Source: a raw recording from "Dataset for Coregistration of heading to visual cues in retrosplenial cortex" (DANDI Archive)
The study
The authors image calcium activity in mouse retrosplenial cortex, in local neurons or in axons arriving from the anterodorsal thalamus or higher visual areas, to ask how this region aligns the sense of heading with visual landmarks. Awake mice are head-fixed in an air-floated circular chamber turned by a motor; the mouse walks with the floor, so its heading relative to the wall cues changes while its head stays still.

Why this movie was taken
It is one of many recordings, here with identical cues on opposite walls. Male mouse SKKS095; axons and boutons from the anterodorsal thalamic nucleus carry virally delivered GCaMP (6s in the file, 7b in the paper), brighter when an axon is active. One fluorescence panel, 1.82 µm per pixel. The clip is an excerpt, 0 to 53.7 s, 180 frames about 0.3 s apart, each averaging 3 raw frames, binned 2x2 and lightly smoothed, with fixed contrast; motion and bleaching are uncorrected. The chamber is still until 3.8 s (heading about -100 degrees), then turns at about 19 degrees/s; it is back at the starting heading at 22.7 and 41.1 s. Whether lights were on is not recorded.

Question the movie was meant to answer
Does fluorescence of these axons change as the chamber turns, where and when, and is any change related to heading?

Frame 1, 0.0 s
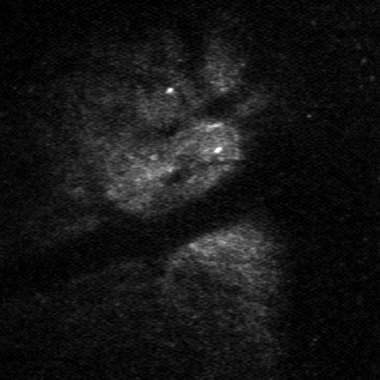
Axons from the anterodorsal thalamic nucleus end in this patch of retrosplenial cortex, where their boutons release glutamate onto local neurons. In other work, many anterodorsal neurons are head-direction cells: each fires over a limited range of headings, driven by vestibular and self-motion signals and anchored by visual landmarks. Spikes reaching a bouton open calcium channels, and GCaMP binds the calcium and brightens within a fraction of a second, then fades more slowly. Rotation should therefore switch different axons on and off in turn, if their tuning holds in a head-fixed mouse whose head is not actually turning. Identical cues on opposite walls make headings 180 degrees apart look alike, so vision alone could not tell them apart.

The chamber is now still, near -100 degrees. The labelled axons form a dense, finely grained felt in two main patches, with no cell bodies evident, as expected of a projection whose somata lie in the thalamus. The dark band between the patches, and the smaller gaps, are probably blood vessels or their shadows. Two compact spots far outshine the felt; they could be active boutons or axon swellings, or simply structures rich in indicator or autofluorescent. One frame cannot separate activity from expression, so this serves as the baseline.

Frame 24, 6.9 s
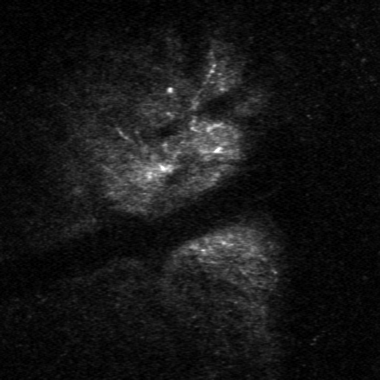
Individual thalamic axons are firing in bouts, and the first bout comes before the chamber moves. From 0.6 s a beaded axon crossing the gap above the upper patch, several short segments beside it and a cluster of boutons within the patch brighten together. They peak by 1.2 s and lose about half the rise in the next second or so, a time course that fits calcium entering during a spike burst and GCaMP then slowly unbinding. The axon and boutons rise a little again near 3 s, probably a second, smaller burst. The same set relights at 6.0 s, peaks near 6.3 s, about 45 degrees into the turn, and is already dimming at 6.9 s. A short fibre ending in a bead at the lower patch's far edge brightens with it, so these pieces are probably branches of one axon reaching both patches, or axons with shared input.

Other thin segments brighten at different times, including one in the lower patch around 3.6 s, so this is not a uniform rise. Slight focus shifts could contribute, but the two compact spots persist throughout, which makes resting indicator or autofluorescence likelier than bursts for them.

Firing at rest and again 45 degrees away does not yet show heading tuning; repeated laps are needed.

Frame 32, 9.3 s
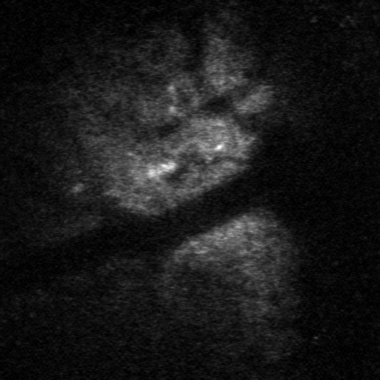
The beaded axon's firing bout has ended, and calcium is clearing from it as the chamber turns on. The axon, the short segment beside the upper patch and the lower patch's end bead go on fading from 6.9 s, and the axon is nearly lost in the felt by about 8.1 s, roughly 60 to 80 degrees into the turn. This steady fade fits GCaMP releasing calcium after the spikes stop. The bouton cluster in the upper patch looks bright until about 9.0 s; it rose in step with the axon but reached the top of the display range at the peak, so its slower fade does not argue for a separate axon.

The change at 9.3 s is probably not neural alone. Within one frame the brain slides sideways by about 6 µm, the patch outlines and vessel gaps change shape, fine fibres blur and one compact spot almost vanishes. The tissue has probably shifted in depth too, perhaps as the mouse stepped or braced, bringing different axons into focus. The broader glow at the patch edges therefore cannot be read as recruitment at this heading.

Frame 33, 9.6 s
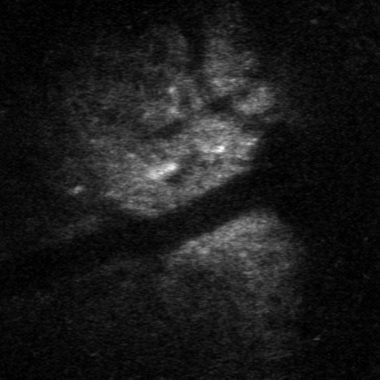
The cortex is still moving relative to the imaged plane, so this interval, about 110 degrees into the turn, gives no clean reading of axon firing. The tissue now lies about 7 µm to the side of its usual place, the vessel gaps in the upper patch narrow and change outline, the fine grain of the felt is replaced almost everywhere, and the compact spot and the elongated bright stretch both look smeared. A spike burst would brighten particular axons without displacing the patches or reshaping the gaps between them. Movement probably also continued within the frame, which averages three raw frames, and a depth change is likely as well.

A small bouton-like spot at the upper patch's edge beside the large dark band, and the clumps of terminals near the vessel gaps, do look brighter. GCaMP can rise this fast, but boutons are only about a micrometre across, so a few micrometres of movement could produce the same change. Brightening that lasts once the tissue settles, or returns at this heading on the next lap, would favour firing.

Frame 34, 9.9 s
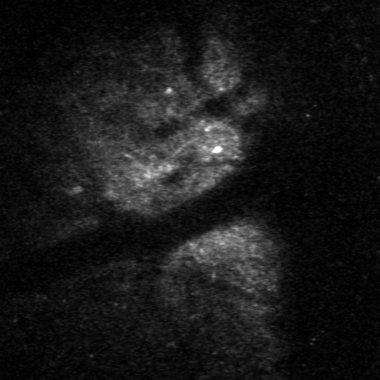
The cortex has largely settled after its movement, probably returning close to its earlier depth, and the axons are sharp again. One compact spot shrinks back to a bright, well-defined body, the vessel gaps widen, both patches pull back from the large dark band's far side, and a thin axon running between the compact spot and the bouton-rich stretch can be traced.

The edge spot that brightened at 9.6 s is gone, so it fails the persistence test and was probably focus rather than firing. The elongated stretch also breaks up into dimmer grains within 0.3 s. Calcium usually leaves GCaMP6s or 7b more slowly than that, so moving out of the plane explains most of this loss.

A small bouton-like spot near the upper rim of the same lobe now stands out. It may be active, or merely refocused. At about 115 degrees into the turn, no heading-related firing can yet be claimed.

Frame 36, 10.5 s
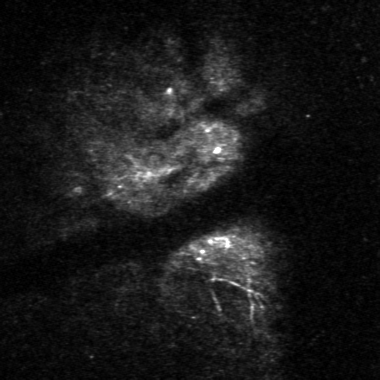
A branched thalamic axon in the lower patch has probably just fired a burst, about 127 degrees into the turn. At 10.2 s only a short stub marks its course; by 10.5 s several thin branches crossing the darker part of the patch, and a cluster of beads and a looped segment near its upper edge, have lit up together. A spike burst would invade all branches of an arbor almost at once, and the beads are probably boutons, where calcium channels are concentrated. Whether one axon or several co-active ones is involved is unclear, since no link joins the beads to the branches.

Depth has changed again too: the elongated stretch in the upper patch sharpens and the felt around it thins, which supports focus as the reason it broke up at 9.9 s. But the compact spots stay sharp and in place, so a shift alone poorly explains so strong and selective a rise. Slow fading would support firing; recurrence near 29.4 s would suggest heading tuning.

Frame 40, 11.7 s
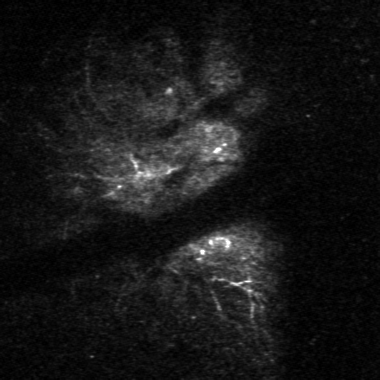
The lower-patch arbor is now clearing calcium after its burst. Its beads and branches peak near 10.8 s and then dim over about a second while keeping their shape, the slow decay predicted at 10.5 s, so firing is now the better reading. One branch breaks the pattern: a side branch joining the main one stands out only from 11.1 s, as the rest fades. It may belong to another axon that fired later, or it may have come into focus.

In the upper patch, a short spur off the elongated stretch sharpens from 11.1 s and is strongest near 11.4 s, about 145 degrees into the turn. This probably reflects a later burst in a different axon. However, long thin fibres emerge around both patches in the same second while the upper compact spot dims, so a depth shift is contributing. Staggered activity fits axons with different preferred headings, but only recurrence about 19 s later would support tuning.

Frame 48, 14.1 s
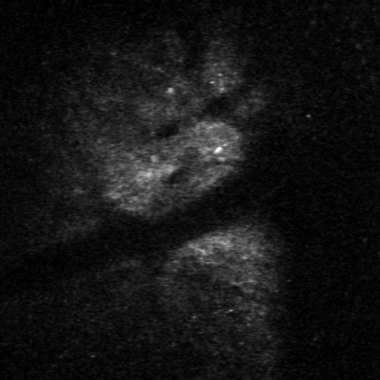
The axons that fired earlier in the turn are falling silent, and GCaMP is releasing their calcium. The lower-patch beads, loop and branches dim in step through 12.9 s and are nearly lost in the felt by 13.8 s, while the upper spur is faint by 12.6 s and gone soon after. The lower arbor's tail lasts about 3 s, or nearly 60 degrees of rotation, so its bright period overstates how long, and over what headings, it fired.

Depth drift probably hastens the loss: fibres around both patches vanish too, the felt coarsens and the vessel gap darkens, though the brightest compact spot persists. A few puncta emerge in the uppermost lobe from about 13 s; they may be newly active boutons or refocused ones.

The mouse passed the heading opposite its start at about 13.3 s, where the cues should look the same, yet the beaded axon active at rest did not visibly relight. One pass with shifting focus is weak evidence against purely visual drive.

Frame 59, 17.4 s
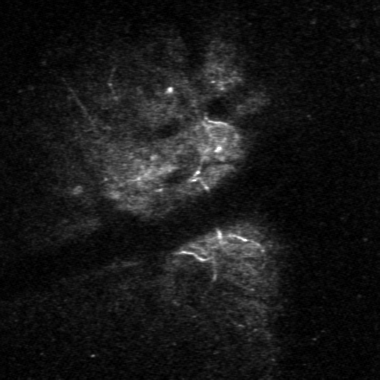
A new group of thalamic axons has begun firing strongly, about 245 to 260 degrees into the turn, after roughly two quiet seconds. Branches along the lower patch's upper edge emerge by 16.8 s with a fainter segment beside the upper patch's vessel gap; by 17.4 s all are brighter, and a strand along the upper patch's rim has joined them. Firing is the best reading: at 15.6 s the outer fibres and compact spots looked much as they do now, so focus was similar, yet these branches were absent.

The build-up over at least 0.6 s suggests sustained spiking, with calcium accumulating faster than GCaMP releases it, as might happen when a head-direction axon nears its preferred heading. The two patches may share one branching axon or hold similarly tuned axons; the rim strand's later rise favours more than one. Return near 36 s would support heading tuning; an equally strong response near 26.5 s, at the opposite heading, would suggest visual-cue symmetry.

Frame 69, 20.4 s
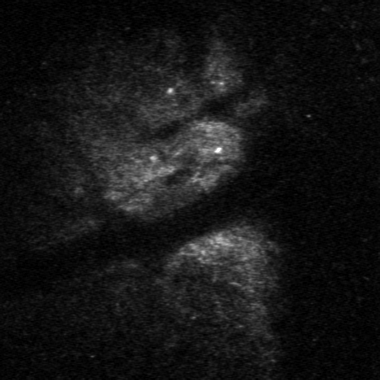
A second arbor in the lower patch fires just as the earlier group is ending. Beads near the patch's upper edge and thin branches crossing its darker part are absent at 18.0 s and bright at 18.3 s, about 275 degrees into the turn. Such an abrupt, joint rise fits a spike burst invading one axon or a few co-active ones. Meanwhile the edge branches dim from 18.3 s, and the segment beside the upper patch's vessel gap lingers until about 19.8 s. By 20.4 s nearly all have faded as GCaMP releases calcium; the outer fibres vanish and the gap changes shape too, so depth drift probably hastens the loss.

The beads and branches match the layout of the arbor that fired near 127 degrees. If it is the same one, it fired twice in one lap, roughly 150 degrees apart. That argues against a single preferred heading, and may reflect the repeated cues or untuned bursting. Responses near 29.4 and 37.2 s would favour a heading-locked pattern.

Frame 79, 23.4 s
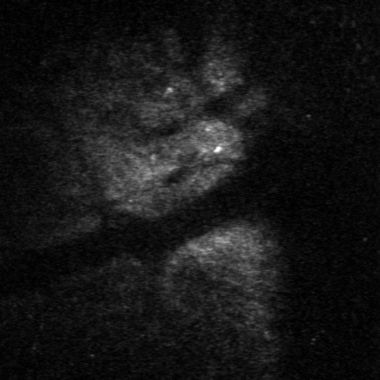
Most of the thalamic axons are quiet as the mouse completes its first lap, with one small exception near the upper patch's rim. A bouton-sized spot there rises by 21.3 s, peaks near 22.5 s, about 330 to 355 degrees into the turn, and is weak again by 23.4 s. A local burst is possible, since the much brighter compact spot beside it persists. But much of the fall comes within 0.3 s, faster than GCaMP usually releases calcium, and no connected branch lights with it. Meanwhile the felt loses its fine grain and another small spot across the vessel gap fades, so depth drift is probably contributing.

The starting heading returns at 22.7 s, yet the beaded axon that fired there at rest does not visibly relight. Either its early bout was not heading-locked, or it is now out of focus. A response between about 24.5 and 25 s, matching the start and peak of its first bout during rotation, is the next test.

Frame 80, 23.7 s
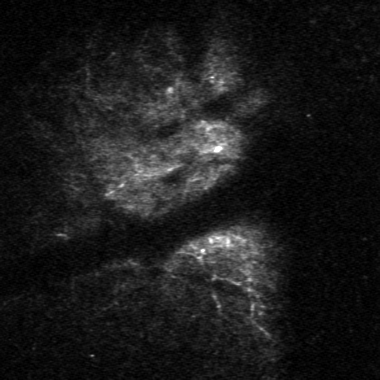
The lower-patch arbor has probably fired again, about 20 degrees into the second lap, although the cortex shifted back into focus in the same instant. Within 0.3 s, beads near the patch's upper edge and thin branches through and beyond its darker part become bright. The layout resembles the arbor of 10.5 and 18.3 s. Outer fibres and the felt's grain sharpen everywhere too, so refocusing explains part of the rise. It may also have revealed a burst already under way, which makes the quiet reported at 23.4 s less secure.

The felt itself brightens by roughly a quarter in both patches, while the empty field outside the tissue does not. That broad rise could be refocusing, weak firing in many unresolved axons as the mouse moved, or both; these frames cannot separate them. The beads roughly double, well beyond the felt, which favours calcium entry there. If this is the same axon, it has been active near 127, 275 and now 20 degrees, which fits recurrent bursting better than one preferred heading or a 180-degree cue pattern.

In the upper patch, the elongated stretch and a short segment at the far edge also brighten; refocusing alone could produce this. Slow fading with focus held would support firing.

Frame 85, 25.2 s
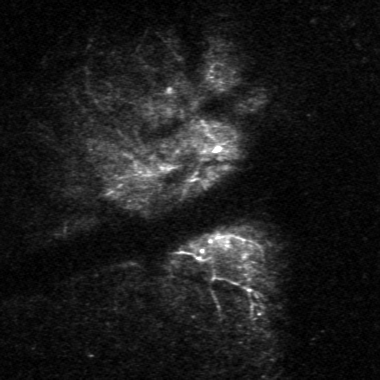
A group of thalamic axons switches on about 36 degrees into the second lap. A branch at the lower patch's tip and an arc along its upper edge brighten abruptly between 24.3 and 24.6 s, along with a strand beside the upper patch's vessel gap, and all stay bright through 25.2 s. The compact spots hold while these branches rise, so firing is likelier than refocusing.

The layout resembles the group of 16.8 to 17.4 s. If it is the same one, it has fired near 245 and now 36 degrees: well off its earlier heading, and about 30 degrees short of the opposite one. That weakens a single preferred heading, and fits cue symmetry only loosely.

The lower arbor's thin branches dim by 24.6 s, then recover sharply at 25.2 s, probably a further burst. Outer fibres are fading as a ring of puncta emerges in the uppermost lobe, so depth drift may contribute.

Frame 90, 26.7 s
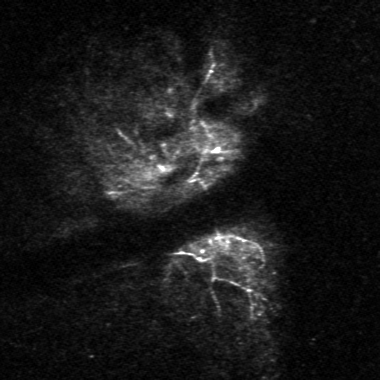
The beaded axon crossing the gap above the upper patch fires again, meeting the test set at 23.4 s only loosely. It begins to rise by 25.2 s, jumps by 25.5 s together with the short segment beside the patch and boutons inside it, and peaks near 26 s, about 50 to 65 degrees into this lap; its earlier bout rose and peaked at 35 to 50. A return within about 15 to 20 degrees is the first hint of heading-related firing, and the shared return makes a single branching axon or co-tuned axons more plausible. The ring of puncta in the uppermost lobe vanishes as it appears, and the compact spot above the patch fades from 25.8 s, so the plane is drifting; but the brightest compact spot and lower branches hold. Its bout at rest remains unexplained by heading.

The strand beside the vessel gap dims by 25.8 s, then strengthens from 26.1 to 26.7 s, while the lower edge arc extends further. That is roughly opposite the 17.4 s heading, so cue symmetry now fits better than I said at 25.2 s, though no such response was noted at this heading on the first lap. Repeats near 43.9 and 45 s would help.

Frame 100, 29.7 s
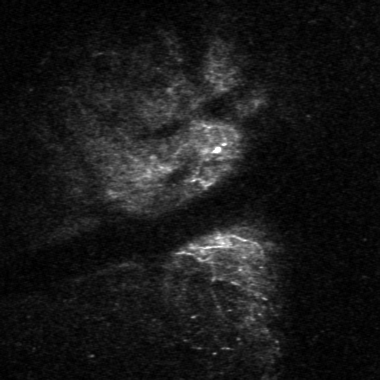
The thalamic axons are handing over again: the beaded axon's set clears its calcium while others burst. The beaded axon and the short segment beside the upper patch fade together, have lost about two thirds of their rise by 28.2 s and are faint by 29.1 s. The strand beside the vessel gap stays strong with the lower patch's tip branch and edge arc until about 28.8 s, then all three decline, so they probably belong to another axon or co-active group.

The lower arbor, already dimming, rebrightens by 28.2 s (about 105 degrees) in its beads and branches, then declines through 29.7 s. This is probably another burst, about 20 degrees before the 127-degree heading of its first-lap burst, so recurrent bursting still explains it better than tight tuning. A brief depth shift contributes: at 27.6 s the beads and a nearby punctum drop out for a frame, and the lower patch's felt then brightens by about a seventh.

From 29.1 s a thin fibre strengthens across the lower patch's upper part. It may be newly firing near 120 to 135 degrees, but puncta emerging deeper in the patch suggest a focus shift. Return near 47.5 s would favour tuning.

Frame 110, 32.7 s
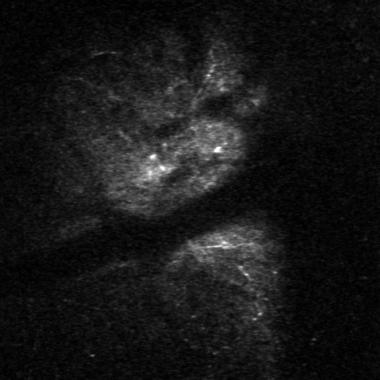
The beaded axon crossing the gap above the upper patch fires again, about 145 to 155 degrees into this lap and only 5 s after its last bout. Between 29.7 and 30.3 s it lights with the short segments beside the patch, boutons inside it and the end bead at the lower patch's far edge. The set peaks near 30.6 s and fades over about 2 s without changing shape, while the brightest compact spot holds, so a burst followed by GCaMP releasing calcium is the best reading. This weakens the heading hint at 26.7 s: the set has fired at rest, between about 35 and 65 degrees on both laps, and now near 150 degrees, where no first-lap bout was noted.

A round body beside the bouton cluster nearly doubles in brightness from 29.7 s and does not fade with the set. It may be a different axon's swelling, active or drifting into focus.

In the lower patch, the edge arc and thin branches fade by 31.2 s, partly perhaps through depth drift, since deeper puncta vanish too. The thin fibre outlasts them and is brightest near 31.2 s, and a short segment and puncta farther along the patch brighten by 31.8 s, probably a different axon firing. Returns near 48.7 and 50.2 s would favour tuning.

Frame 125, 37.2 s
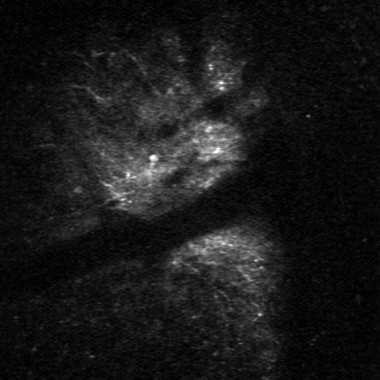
The axon group along the lower patch's upper edge fires again, but early and briefly, so the test set for 36 s is met only loosely. As the thin fibre there fades, a branch at the patch's tip and a short segment of the edge arc light by 34.2 s, about 225 degrees into this lap, then sink into the felt by 35.7 s. On the first lap, similar branches built up at 245 to 260 degrees. Broad tuning could allow this, but so could recurrent bursting, since the group also lit near 36 degrees.

The round body beside the upper patch's bouton cluster keeps gaining until about 34.2 s and then stays bright, outshining the original compact spots. So steady a signal fits slow drift into focus, or sustained firing, better than a single burst.

At 37.2 s a cluster of branches at the upper patch's far corner and a second small body beside it appear within 0.6 s, perhaps a burst near 285 degrees. However, outer fibres and puncta in the uppermost lobe sharpen with them, while one compact spot dims, so a depth shift probably explains much of the change. The lower arbor shows only faint branches and puncta, giving no clear repeat of its 275-degree burst.

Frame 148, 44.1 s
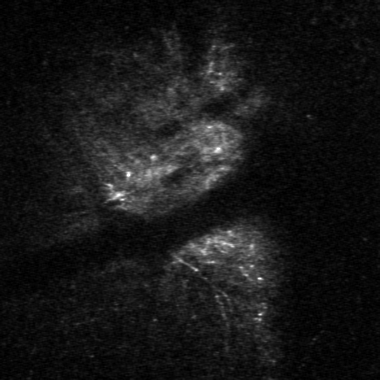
A group of thalamic axons not clearly seen before lights in both patches near 285 to 300 degrees and stays bright into the third lap. By 37.5 s a shaft in the upper patch links the round body to the smaller body and the far-corner branches, while in the lower patch a straight fibre runs from near the tip into the darker part and forks into two beaded strands. This fibre takes a different course from the tip branch, which stays dark with the edge arc. The upper shaft fades over 2 to 3 s, as after a burst, but both bodies and the corner cluster last to 44.1 s; the bodies are probably swellings or large boutons on that axon. The joint rise fits one axon branching to both patches, or axons with shared input.

A depth shift contributes, perhaps strongly. The felt's fine pattern changes near 37 s, outer fibres sharpen, and the brightest compact spot, which is not on this shaft, loses more than half its contrast before partly returning near 42 s. The fork dims and recovers near 40.2 and 42.9 s, with the corner cluster, which could be renewed spiking or small refocusing.

The beaded axon above the upper patch does not relight between 35 and 59 degrees on this lap, weakening its tuning, although depth drift could hide it.

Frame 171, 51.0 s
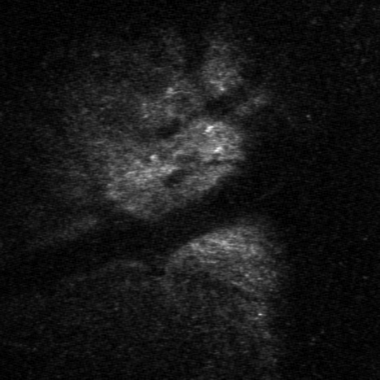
The thalamic axons that were active early in this lap fall silent or leave focus, and this window probably cannot separate the two. The far-corner cluster, the bodies beside it and the lower patch's forked fibre dim together after 44.1 s, are faint by 46.5 s (about 105 degrees) and are nearly lost by 47.4 s, except for the round body, which fades more slowly. Calcium clearing from GCaMP would fit that pace, and the shared decline supports one axon or a co-active group spanning both patches. However, the brightest compact spot regains contrast over the same seconds, the felt turns smoother and the vessel gaps change shape. A depth shift therefore probably contributes.

The bouton-like spot at the upper patch's rim rises from 47.4 s, is bright at 48.6 and 49.8 s (about 145 to 170 degrees), then weakens. A burst is possible, roughly opposite its first-lap peak near 340 degrees, but refocusing could do the same. Neither the beaded axon nor the lower arbor clearly relights at its test headings; with focus changed, those failures only weakly count against tuning.

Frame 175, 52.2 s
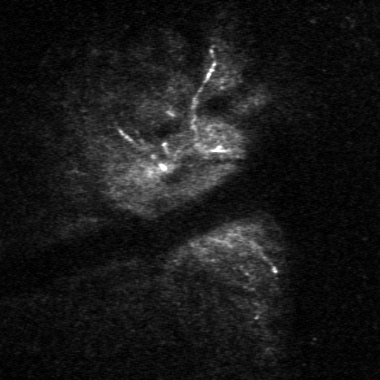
The beaded axon crossing the gap above the upper patch fires again, about 200 to 215 degrees into the third lap. It is absent at 51.0 s, faint at 51.3 s, traceable by 51.6 s and brighter through 52.2 s. The short segments beside the patch and an intensely bright bouton cluster inside it rise in step, and so does the fibre ending in a bead at the lower patch's far edge, as in this set's earlier bouts. This is the fourth return of the same set after its bout at rest, so one axon branching to both patches or a tightly co-active group is now the best reading. The build-up over about 0.6 to 0.9 s suggests continued spiking.

Depth also shifts, since the bouton-like rim spot fades and the vessel gaps change shape, but the set's selective, progressive rise favours firing. Its onsets after rotation began, near 40, 50, 145 and now 200 degrees, fit neither one heading nor clean 180-degree symmetry; recurrent bursting fits better.

In the lower patch, a separate strand near the upper edge also sharpens by 51.3 s.

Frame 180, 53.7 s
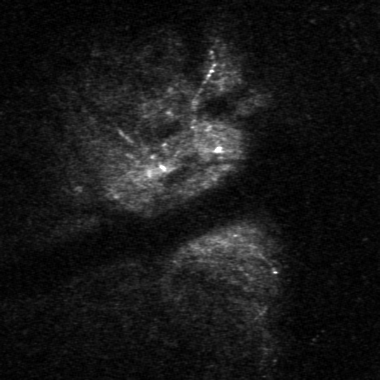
The beaded axon's spiking has probably stopped, and GCaMP is starting to release its calcium at roughly 225 to 245 degrees into the third lap. The axon holds to about 52.5 s, then dims with the short segments beside the upper patch and the lower patch's end bead while keeping its course. By 53.7 s the axon and segments have lost about 40 to 50 percent of their rise, so it is still visible when the clip ends. The intensely bright bouton cluster appears to dim least, but it is at the top of the display range, so its true fall is hidden. A thin line beside the compact spot fades too, leaving the spot.

In the lower patch, the branch sinks away first and its end bead persists, as boutons with more indicator would. A fibre at the far end appears at 52.5 s and fades by 53.7 s; a brief burst or depth drift fits, since the felt's grain also changes.

Overall, these axons fire in selective, repeated bouts during rotation, some of them together across both patches, but under three laps with shifting focus show no convincing heading tuning.

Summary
Axons from the anterodorsal thalamus end in retrosplenial cortex, where spikes open calcium channels in their boutons and GCaMP brightens, then dims over a second or more. Individual axons fired selectively, each in bouts. A beaded axon above the upper patch, with nearby segments and boutons and a beaded fibre end in the lower patch, fired at rest by 1.2 s, peaked again near 6.3, 26, 30.6 and 52.5 s, and was only partly dimmed at 53.7 s. A lower-patch arbor, dark at 0 s, was bright at 10.5 s, and a similar layout lit near 18.3, 23.7, 25.2 and 28.2 s. Axons along the lower patch's upper edge, with a strand in the upper patch, were bright around 17 to 19 and 24.6 to 29 s and briefly at 34 s. A different group, a forked fibre in the lower patch and a shaft with far-corner branches in the upper, appeared at 37.5 s and faded after 44 s. Many bouts rose within a second and lost half their rise in about 1 to 2 s, as expected of spiking followed by calcium release from GCaMP. The cortex also moved, by 6 to 7 µm sideways at 9.3 to 9.6 s, and changed depth then and near 23.5 and 37 s. The felt brightened with some of these shifts, by about a third or more near 24 s, so some changes may not be neural.

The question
Partly. Fluorescence does change during rotation. The clearest changes are in particular axons of both patches: compare the lower arbor at 0 and 10.5 s, or the beaded axon at 23.4 and 26.1 s. A broader glow, as at 24 s, came with focus shifts. Similar firing before 3.8 s shows that turning is not required. Any relation to heading is unproven. The beaded axon began firing near 40 and 50 degrees on successive laps, but also near 145 and 200 degrees (30.0 and 51.3 s) and not at 35 to 59 degrees on the third lap; its lap-to-lap similarity was no better than chance alignment. The lower arbor lit near 125, 275, 20, 50 and 105 degrees. The edge group was strongest near 265 degrees on lap 1 and near 40 to 120 degrees on lap 2, an alternation rather than the two responses per lap that cue symmetry predicts. Fewer than three laps, uncorrected motion and unknown lighting leave weak tuning possible.

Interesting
1. Separate pieces fire together across both patches: the beaded axon with the lower patch's end bead (correlation about 0.8), the edge branches with the upper vessel-gap strand (about 0.9), and the far-corner group with the lower forked fibre (above 0.9, though a shared focus shift inflates this one). They may be single axons that branch to both patches, or axons with shared input. I am fairly sure of the co-activity for the first two, unsure of the cause. Motion-corrected correlations and sparse labelling with traced arbors could decide.

2. Bouts recur only seconds apart and also occur at rest. They could reflect arousal, attempted movement or thalamic bursting, or a heading signal that drifts because the head is fixed. In rats, head-direction cells of this nucleus kept firing but lost directional specificity under disorienting rotation (PMC9770022). Confidence is moderate that bouts recur, low on why. Pupil, movement and thalamic spike recordings over many laps, in light and dark, would help.

3. A round body in the upper patch, distinct from the original compact spots, brightened from about 30 s, and at 37.5 s a shaft appeared to join it to a smaller body and the far-corner branches. It may be an axon swelling with sustained calcium, or may simply have drifted into focus as one original spot dimmed. Confidence is low; a structural co-label, calcium-insensitive excitation and depth stacks would test it.

